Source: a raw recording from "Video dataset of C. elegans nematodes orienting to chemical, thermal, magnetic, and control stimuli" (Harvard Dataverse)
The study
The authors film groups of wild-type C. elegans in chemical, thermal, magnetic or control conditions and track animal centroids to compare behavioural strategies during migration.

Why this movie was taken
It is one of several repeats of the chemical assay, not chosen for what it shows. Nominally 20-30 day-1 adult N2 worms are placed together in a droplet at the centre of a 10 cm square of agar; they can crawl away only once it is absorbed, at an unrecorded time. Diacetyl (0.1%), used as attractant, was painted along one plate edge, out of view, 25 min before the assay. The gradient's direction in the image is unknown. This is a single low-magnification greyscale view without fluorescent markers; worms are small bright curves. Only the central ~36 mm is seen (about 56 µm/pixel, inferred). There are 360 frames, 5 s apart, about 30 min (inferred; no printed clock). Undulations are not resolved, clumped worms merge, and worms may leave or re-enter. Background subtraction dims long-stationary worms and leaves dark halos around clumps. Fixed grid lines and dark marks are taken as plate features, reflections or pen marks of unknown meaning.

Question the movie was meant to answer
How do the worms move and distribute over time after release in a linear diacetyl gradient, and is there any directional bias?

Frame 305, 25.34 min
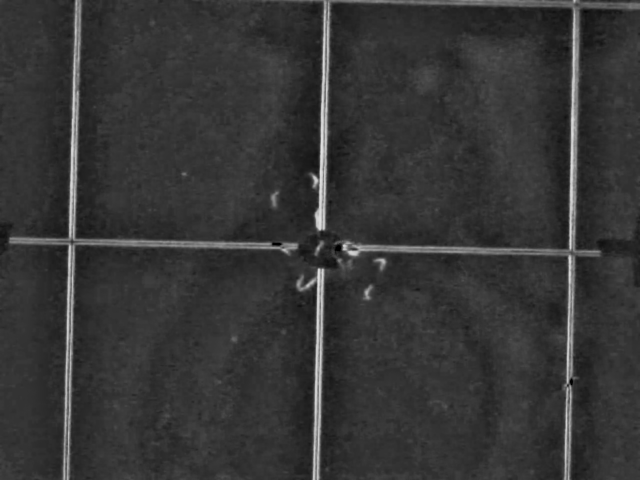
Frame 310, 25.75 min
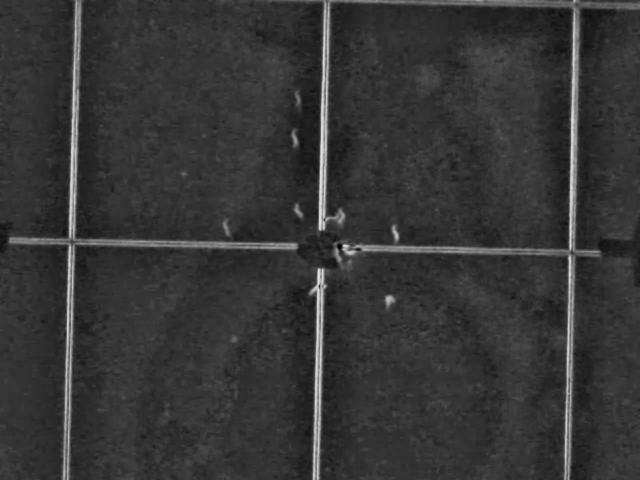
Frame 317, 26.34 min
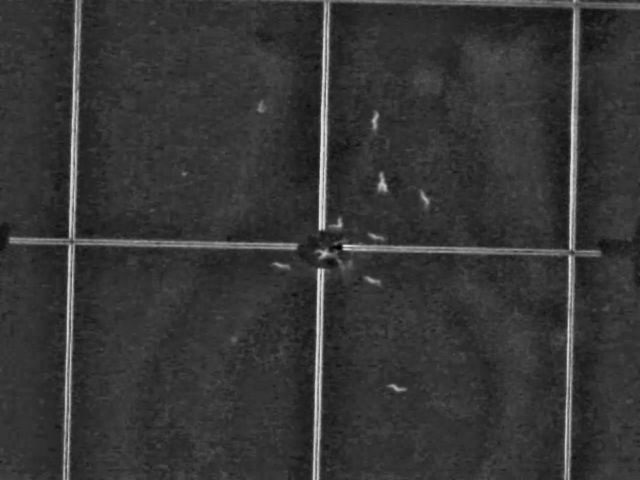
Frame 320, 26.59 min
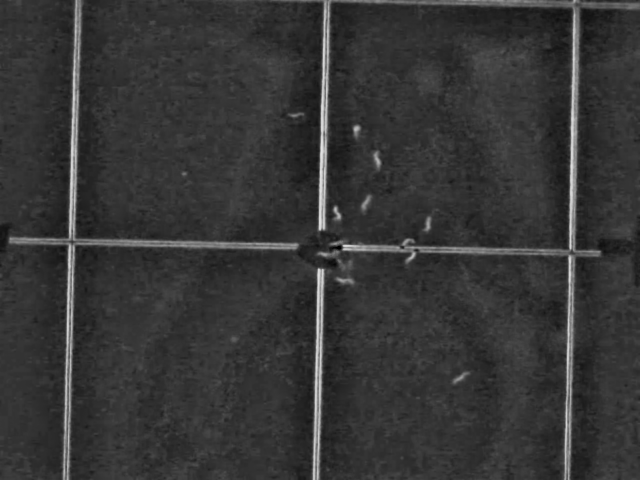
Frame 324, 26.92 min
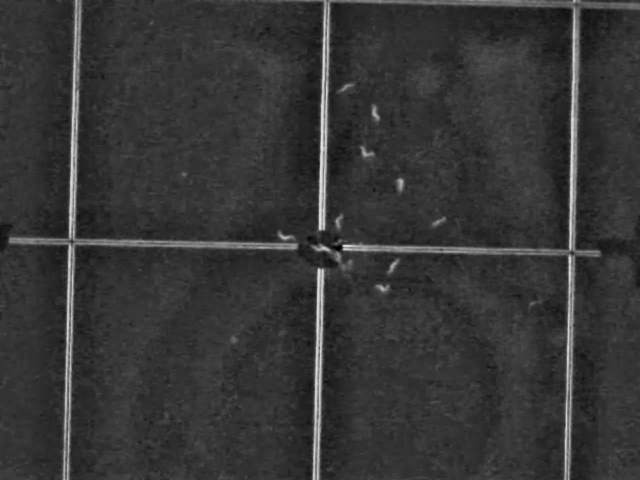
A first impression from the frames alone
A near-even scatter became one-sided within about 70 s, after exits from the rim were no longer one-sided. Seen: around 25.3-25.75 min roughly half of the free worms lay on the normally unused half. By 26.9 min almost all lay on the favoured half, and at 27.3 min no clearly free worm remained on the other. Several on the unused side turned round and crossed back or passed the release point. Inference: this acts as a natural experiment. Exit position cannot explain it, because these worms had already left on the other side, so turning probably depends on place or direction. Diacetyl steering through AWA would do this. So would return to the release site, another plate asymmetry such as light, moisture or tilt, or chance with about ten animals whose identities can swap.

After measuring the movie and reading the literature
Stray worms came back, probably by ordinary steering
Six worms that had strayed to the little-used left side of one scented plate had all left it about 85 seconds later; over the whole movie, sharp turns followed leftward crawling about five times as often as rightward crawling, which fits ordinary odour search but does not prove that the odour was the cause.

The event is real, but it is one event in one movie, and its cause cannot be tested here because the odour edge is not recorded. At 25.3-25.8 min, four to six free worms lay left of the vertical line and three or four right; at 26.6-26.9 min it was one against nine, and from 27.2 min none was free on the left until one reappeared at f334. Part of the nine are fresh exits. Of six left worms at f310, five crossed and one returned to the clump. Two crossed 6-11 mm from the release point, one came back from far left past the rim, and two were already near the rim. Isotropic random walks leave one or none in 2-5% of runs, but the window was chosen because it looked striking.

The better test is the rest of the movie. Before the event, leftward-heading worms turned sharply in 41% of scored steps (n=39) and rightward-heading worms in 8% (n=134), from 27 track fragments; axis-scanned rotation gives p=0.004. Across the movie the contrast appears on both halves (left 14/26 vs 1/11; right 14/40 vs 17/198), so homing to the release site is not enough, though an added place effect is not excluded.

I then tested the obvious artefact. At 5 s sampling, brief reversals during long runs look like turns from the minority heading, and control worms show this relative to their own net direction. Re-aligning control tracks to this movie's directions gives about 0.1 of the 0.33 difference; the observed excess remains (p=0.002 whole movie, 0.009 before the event). So aliasing explains about a third of it. Against the reading, only 8 of 16 fragments with both headings show more leftward turning (4 of 7 before the event), left-half drift is not significant, and turns show no clear directed exit. The bias is shown for pooled steps, not per animal.

On the same axis, two of three other diacetyl movies show a weaker bias, one does not reach significance, and two of two controls show none; those movies were not re-tested for aliasing. One control is strongly left-sided without a turning bias, so occupancy alone says little about odour. All four diacetyl movies lean right despite stated random rotation, so a shared orientation or a rig asymmetry is possible.

Smoothing and background subtraction cannot move worms across the line; excerpting at the left-hand peak can exaggerate the swing, and sparse sampling inflates the turn contrast. Heading-dependent turn rates are textbook. The first reader's directional reading is moderately supported, place is unresolved, and diacetyl is about even odds. The preprint could not be read.

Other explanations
1) Return to the release site. Against: 2 of 6 crossed 6-11 mm away from it; outward-heading term about 0 (0.12, CI -0.42 to 1.20), and on the right half the inward heading is the one with more turns. For: 1 of 6 returned to the clump and 1 passed its rim; turns on the left ended inward (cos 0.65, n=17). About 8%. 
2) Chance plus peak selection. For: one event, post hoc window, two of six worms beside the rim. Against: P(<=1)=0.016-0.053. About 12% as sole cause. 
3) Reversal aliasing combined with one-sided exit, imitating a turning bias. Tested: explains about 30% of the effect; the rest exceeds aligned controls (p=0.002-0.009). Controls crawl at similar speed but are other plates. About 10% as the whole effect. 
4) Another plate or rig asymmetry as the cue instead of odour. All four diacetyl movies lean right although rotation was said to be random; shared orientation or a rig bias would do it. Two controls lack the bias. About 30%. 
5) Place-dependent turning. At matched leftward heading 14/26 on the left vs 14/40 on the right: too few to exclude an added place effect. 
6) Fresh exits on the right: real contributor to 9:1 but cannot empty the left. 
7) Drift or detection loss: against.

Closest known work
PMC5662291 (opened, passages), nearest: worms in a gradient turn more when heading the unfavourable way and keep longer runs the favourable way. Same statistic; differs: worms in a thermal gradient of known direction. Nothing of principle is left as new. 
PMC6054637 (opened, passages): summarises pirouette bias and directed pirouette exits in worm chemotaxis; AWA activity, which responds to diacetyl, suppresses turns. Same: more turns in the wrong direction. Differs: known gradient, neural recording; directed exits are not seen clearly here. 
PMC11953739 (opened, passages): uses opposed arenas to control for unknown gradients; this is rival 4. 
PMC10680870 (opened, abstract only): butanone, biased random walk plus weathervaning. 
PMC5898907 (opened, passages): same laboratory, magnetic assay; no such result in the passages read. 
PMC12324552 (not opened): steering and turns in worm chemotaxis.

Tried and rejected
Results that went against the reading: (a) left-half mean drift not significant (+2.0 px/5 s, CI -1.3 to 6.2, 13 tracks), and whole-field rightward drift before f298 not significant (1.7, CI -0.5 to 3.9). (b) No clear post-turn bias to the right: turns entered leftward end rightward (cos 0.54 left, 0.30 right half), but turns entered rightward end leftward (-0.35, right half), as reversal alone would give. (c) Per-track counts 8 of 16 and 4 of 7. (d) Measured against each track's initial direction, CTX9 shows little (0.22 vs 0.18), as expected if the axis is fixed in space rather than by exit, but it is not evidence for odour. (e) Own-net-direction effect in controls shows the measure is inflated by reversals. (f) CTX8 not significant. (g) CTX3 has an outward-heading effect (-0.46 to -0.70), so its bias is mixed. (h) CTRL3 is 79% left at 100-220 px without a turning bias, so occupancy is no test of odour. Not run: weathervane curving, since undulations and 5 s sampling do not resolve it.

